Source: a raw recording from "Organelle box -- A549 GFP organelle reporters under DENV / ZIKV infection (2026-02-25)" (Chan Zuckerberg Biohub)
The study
Live human lung adenocarcinoma cells (A549), each well carrying one GFP-tagged organelle marker, are imaged every 6 h in uninfected, Dengue-virus-infected and Zika-virus-infected wells.

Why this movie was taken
It is one field of uninfected control well A5, one of 16 uninfected fields (wells A5 and B5) filmed with this marker for comparison with nine Dengue and nine Zika fields. Nobody chose it for what it shows. Left panel: GFP-tagged GOLGA2, a Golgi apparatus marker, as a maximum projection that may not span the cells' whole depth (spinning-disk confocal; gamma 0.7, brightest parts can saturate). Right panel: label-free phase of the same field, one plane. Only a minority of cells on this plate appear to carry the tag. Scale 0.352 µm per pixel; fluorescence is shown reduced in size. There are only 4 frames, at 0, 6, 12 and 18 h after the first, so cells can move, divide or detach unseen between them. Filming began a few hours after virus was added to the infected wells; this well received none. Bleaching, drift and focus are uncorrected.

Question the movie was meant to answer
Without virus, what do the Golgi marker's distribution and brightness and the cells' shape, number and position look like over 18 h, and do they change?

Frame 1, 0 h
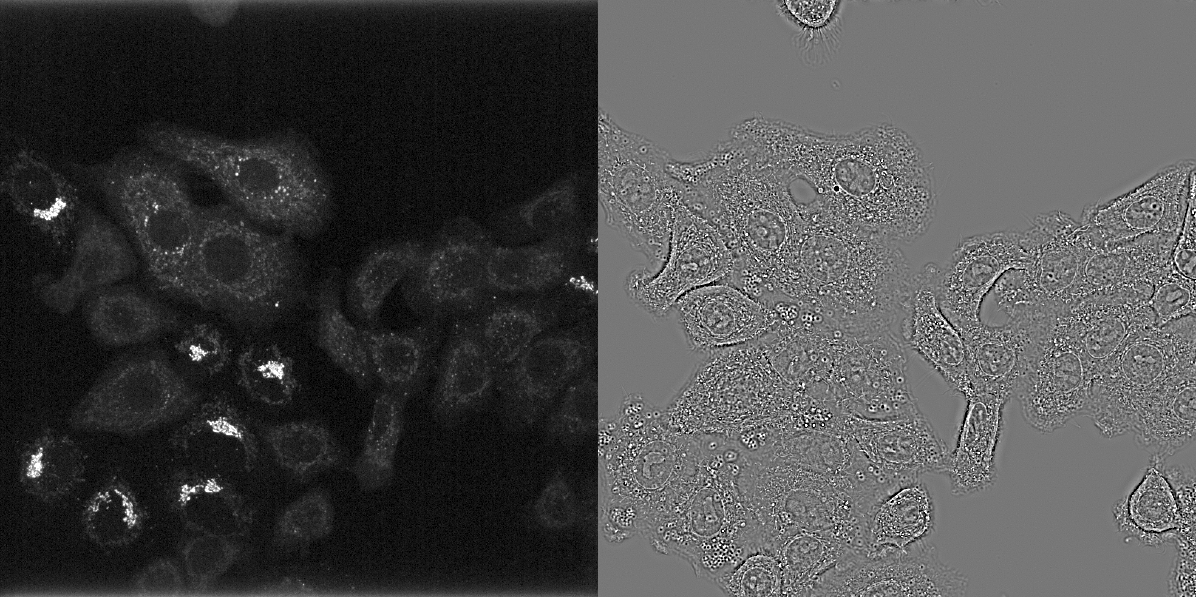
These A549 cells are lung epithelial cells that grow as flat, adherent islands. In each, the Golgi receives newly made proteins and lipids from the ER, modifies them and sorts them onward. GOLGA2 (GM130) is a matrix protein of the cis face, where it helps tether incoming vesicles and link stacks into a ribbon. In other mammalian cells, microtubules and dynein gather that ribbon beside the centrosome, and it disperses in mitosis. Dengue and Zika replicate on ER membranes and their particles mature through the Golgi, so this uninfected well shows how much Golgi shape varies without virus.

At this start, the tagged cells have interphase-like Golgi. In about eight, GOLGA2 fills a granular patch on one side of the nucleus, and in one it curves around the nucleus as two arms; a fainter lacy signal beyond may be tag on other membranes or in transit. Most neighbours show only a dim haze, probably autofluorescence rather than a lost Golgi. A few large cells in the upper island carry small perinuclear puncta, which could be weak tagging, a scattered Golgi or autofluorescent lysosomes.

Most cells are spread, with clear nuclei and nucleoli, and have open substrate to move into. One rounded cell at the field's edge is held by fine retraction fibres, so it may be entering division or detaching.

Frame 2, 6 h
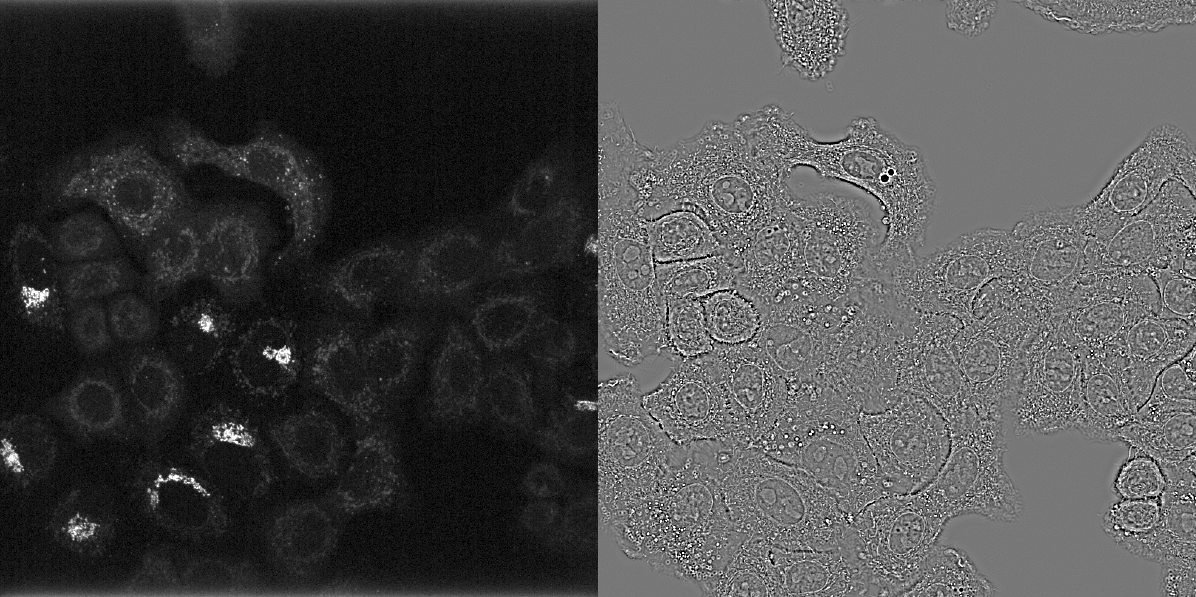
Over these six hours the tagged cells keep their Golgi gathered beside the nucleus while remodelling its outline. The two-armed ribbon has probably drawn into a compact granular patch, and a neighbour's two linked clumps now form a continuous arc around its nucleus. This suggests the stacks stay linked as the ribbon shifts, probably with its microtubule support as cells move. About the same number of tagged Golgi remain, and in the seven that can be followed the summed GOLGA2 signal is nearly unchanged (about 3% lower, within what focus and saturation could cause). None is dispersed as in mitosis.

The untagged and dimmest cells probably divided at several places. Four small cells now sit where two stood in the left island, two nuclei replace one large cell below them, and a tight pair occupies a single cell's place at the lower right. In the upper island, two smaller nuclei probably replace one broad nucleus, though cells shifted there and the match is less certain. Mitosis itself went unseen.

Cells also spread and migrated, joining the two islands and raising cover from about 59% to 69% of the field, while one upper cell stretched into a crescent around a widened gap. A spread cell now stands near the earlier rounded one, so that cell may have re-adhered or divided rather than detached.

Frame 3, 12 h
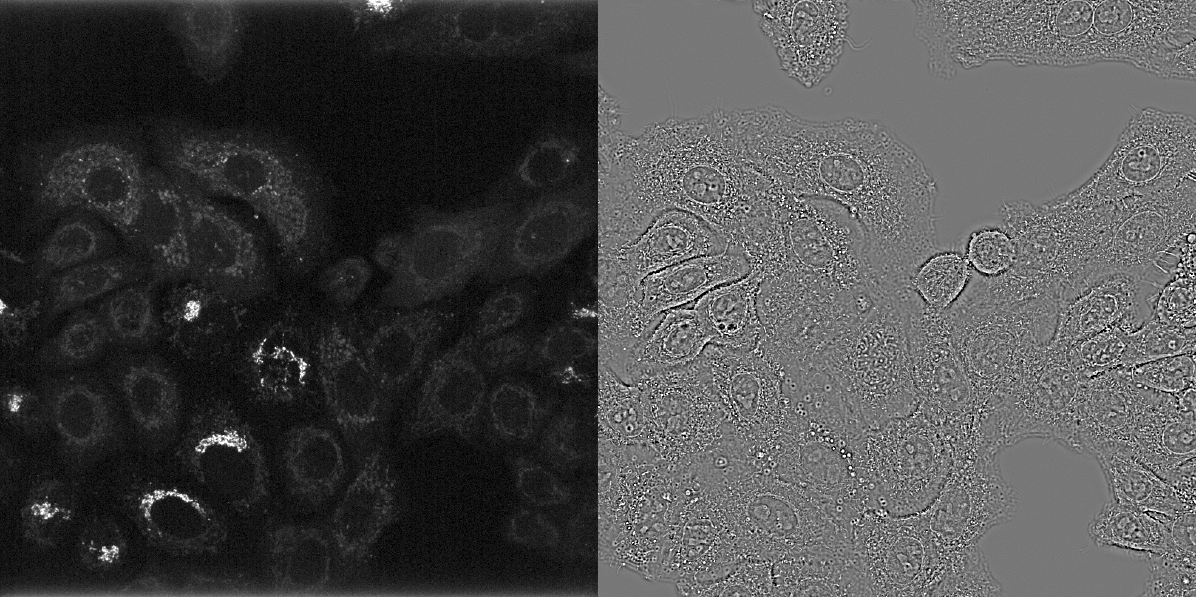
One tagged cell has loosened its Golgi: the two linked clumps beside its nucleus are now a broken ring of beads and short strands around and apparently over it, holding roughly 90% of the earlier GOLGA2 signal. The ribbon has therefore rearranged without clear loss of marker, and has probably partly unlinked, as known for G2 in other mammalian cells (PMC9263219); in human RPE1 cells the ribbon also extends to encircle the nucleus in G2 (PMC7290758). Its nucleus has turned coarsely mottled, without a clear rim or nucleoli, which fits early chromatin condensation. The cell remains flat, so simple stretching of the ribbon or recovery after an unseen division is less likely but possible. A neighbour's patch has spread into a cap along its nucleus, while the earlier arc persists.

At the lower left, a tagged, granule-rich cell has probably divided: two smaller granule-rich cells, each with its own Golgi, lie on either side of its former place. At the field's edge nearby, a large tagged nucleus and Golgi have given way to a smaller nucleus and a patch with about 40% of the signal, perhaps one daughter of a second division, or an incoming cell.

Two untagged cells, rounded and touching, have probably just divided. The tight pair at the lower right has been replaced by flat, spread cells, as expected after mitosis, but the four small cells in the left island are still narrow and tall-edged. The crescent-shaped cell has broadened over most of its gap, and a wide cell with two adjoining nuclei has advanced in from above.

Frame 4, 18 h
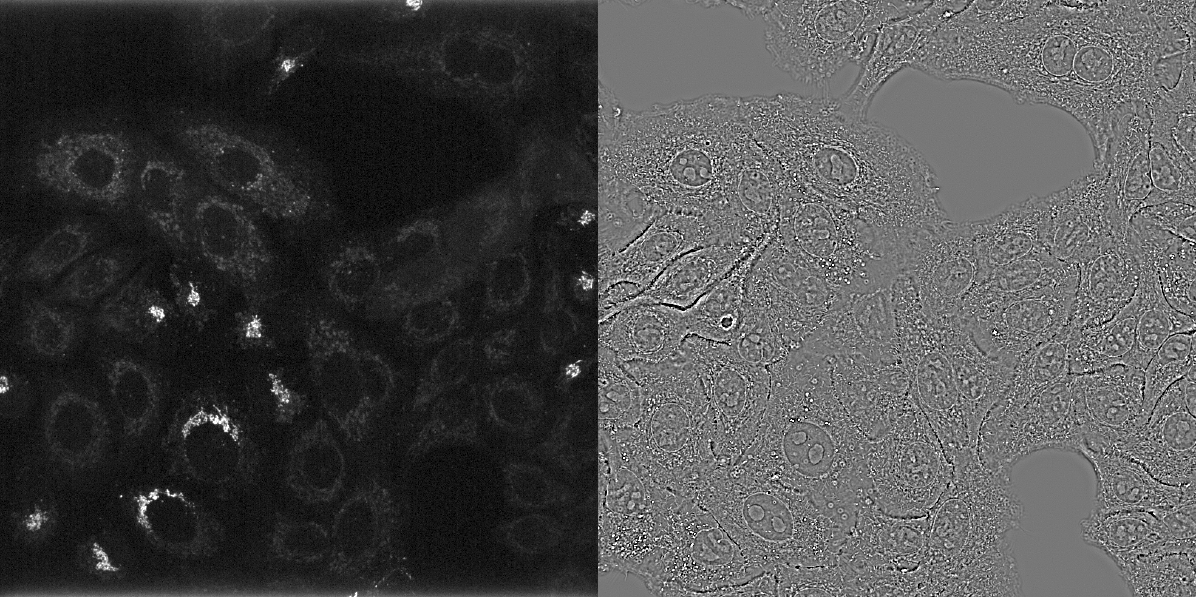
The tagged cell whose Golgi had loosened has probably divided: in place of its broken ring, two compact GOLGA2 patches now lie on either side of its former position, each with about half of its signal and together matching it. This favours the late-G2 reading over simple stretching or recovery from an earlier division. In other mammalian cells, the ribbon unlinks before mitosis, its membranes are partitioned, and each daughter rebuilds a Golgi (PMC9263219), which is typically compact beside the centrosome in G1 (PMC7290758). A compact patch just above also became two patches of similar strength, probably by another division, although mitosis went unseen and migration could contribute. One of these patches lies against two adjoining nuclei, so an overlapping neighbour or a binucleate daughter is possible.

Two large neighbours keep broad ribbons along their nuclei, one sprouting short strands, so remodelling also continues without dispersal. Their total GOLGA2 signal is close to its starting level, arguing against strong general dimming, and more tagged patches are visible, some probably brought in by migration.

The two rounded untagged cells are gone, and spread cells occupy that area, consistent with post-mitotic flattening. Cells have bridged the islands, including a slender tagged cell above, enclosing one gap while open space remains at the sheet's margins. Without virus, Golgi shape varies widely while the sheet grows.

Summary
The Golgi modifies and sorts newly made proteins and lipids, and GOLGA2 marks its cis face. In other mammalian cells, microtubules support a ribbon of linked stacks, compact beside the centrosome in G1. In RPE1 cells the ribbon extends along the nucleus in S phase and largely encircles it in G2 (PMC7290758). It unlinks before mitosis so that each daughter can rebuild it (PMC9263219).

At 0 h, about eight tagged cells carried a granular patch or arc beside the nucleus. By 6 h the patches had changed outline but stayed gathered. Among the untagged and dimmest neighbours, small paired or clustered cells had replaced larger ones, probably through division. At 12 h, one tagged cell's Golgi had become a broken ring over a mottled nucleus, a granule-rich tagged cell at the lower left had probably become two, and two untagged cells were rounded and touching. By 18 h, two compact patches flanked the broken ring's former place, and another single patch had become two. These are probably daughter Golgi, although mitosis was never seen. Two large cells kept broad ribbons along their nuclei. Meanwhile the cells spread, migrated and joined the islands into a sheet.

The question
The movie answers it partly. Without virus, GOLGA2 stays mostly in perinuclear patches, arcs or caps in all four frames, but its shape changes considerably. The strongest change is the broken ring at 12 h, followed by two patches at 18 h that each hold about half of its signal. The two broad Golgi that can be followed throughout end within about 15% of their starting signal, so there is no strong general dimming, though saturation and uncorrected focus and bleaching limit that judgement. Tagged patches rose from about nine, counting one at the edge, to about thirteen by 18 h, probably through division and some entry from outside. Cells stayed largely flat and adherent, with brief rounding, while visible nuclei rose from about 33 to about 50 and cover from about 59% to 84% of the field. Six-hour gaps leave lineages uncertain, and one field with few tagged cells cannot set the range for uninfected cells.

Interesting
1. The broken ring, over a nucleus that looked condensed, came before two compact patches (12 to 18 h). A fragmented GOLGA2 pattern may therefore be normal G2 or prophase and could be mistaken for viral damage, since dispersed GM130 is reported in Vero and BHK-21 cells infected with Dengue or Zika at 48 h (PMC8648732). I am moderately sure. Cell cycle is not the only source of variation: in another uninfected field, a large flat cell kept a loose, beaded Golgi in all four frames. Imaging every 5–10 minutes with a DNA or cell-cycle reporter would test it.

2. The two cells with broad ribbons stayed apparently undivided from 0 to 18 h, and their nuclei are among the largest at 18 h (roughly 260 µm², against about 110–240 µm² in nine others), while nearby cells with compact Golgi probably divided. They could be polyploid, slow-cycling or in long S or G2, when RPE1 ribbons also spread along the nucleus, or their Golgi extent may scale with cell size. I have low to moderate confidence, since identities are inferred. Lineage tracking, DNA content and EdU labelling would separate these.

3. Two nuclei lie close together in the upper right at 12 and 18 h with no clear boundary between them, and at 18 h they share one perinuclear haze, suggesting a binucleate cell from failed cytokinesis or fusion. I have moderate confidence, because thin borders can be invisible in one phase plane. A membrane label with a nuclear stain would settle whether it is one cell, and longer tracking would reveal its origin.

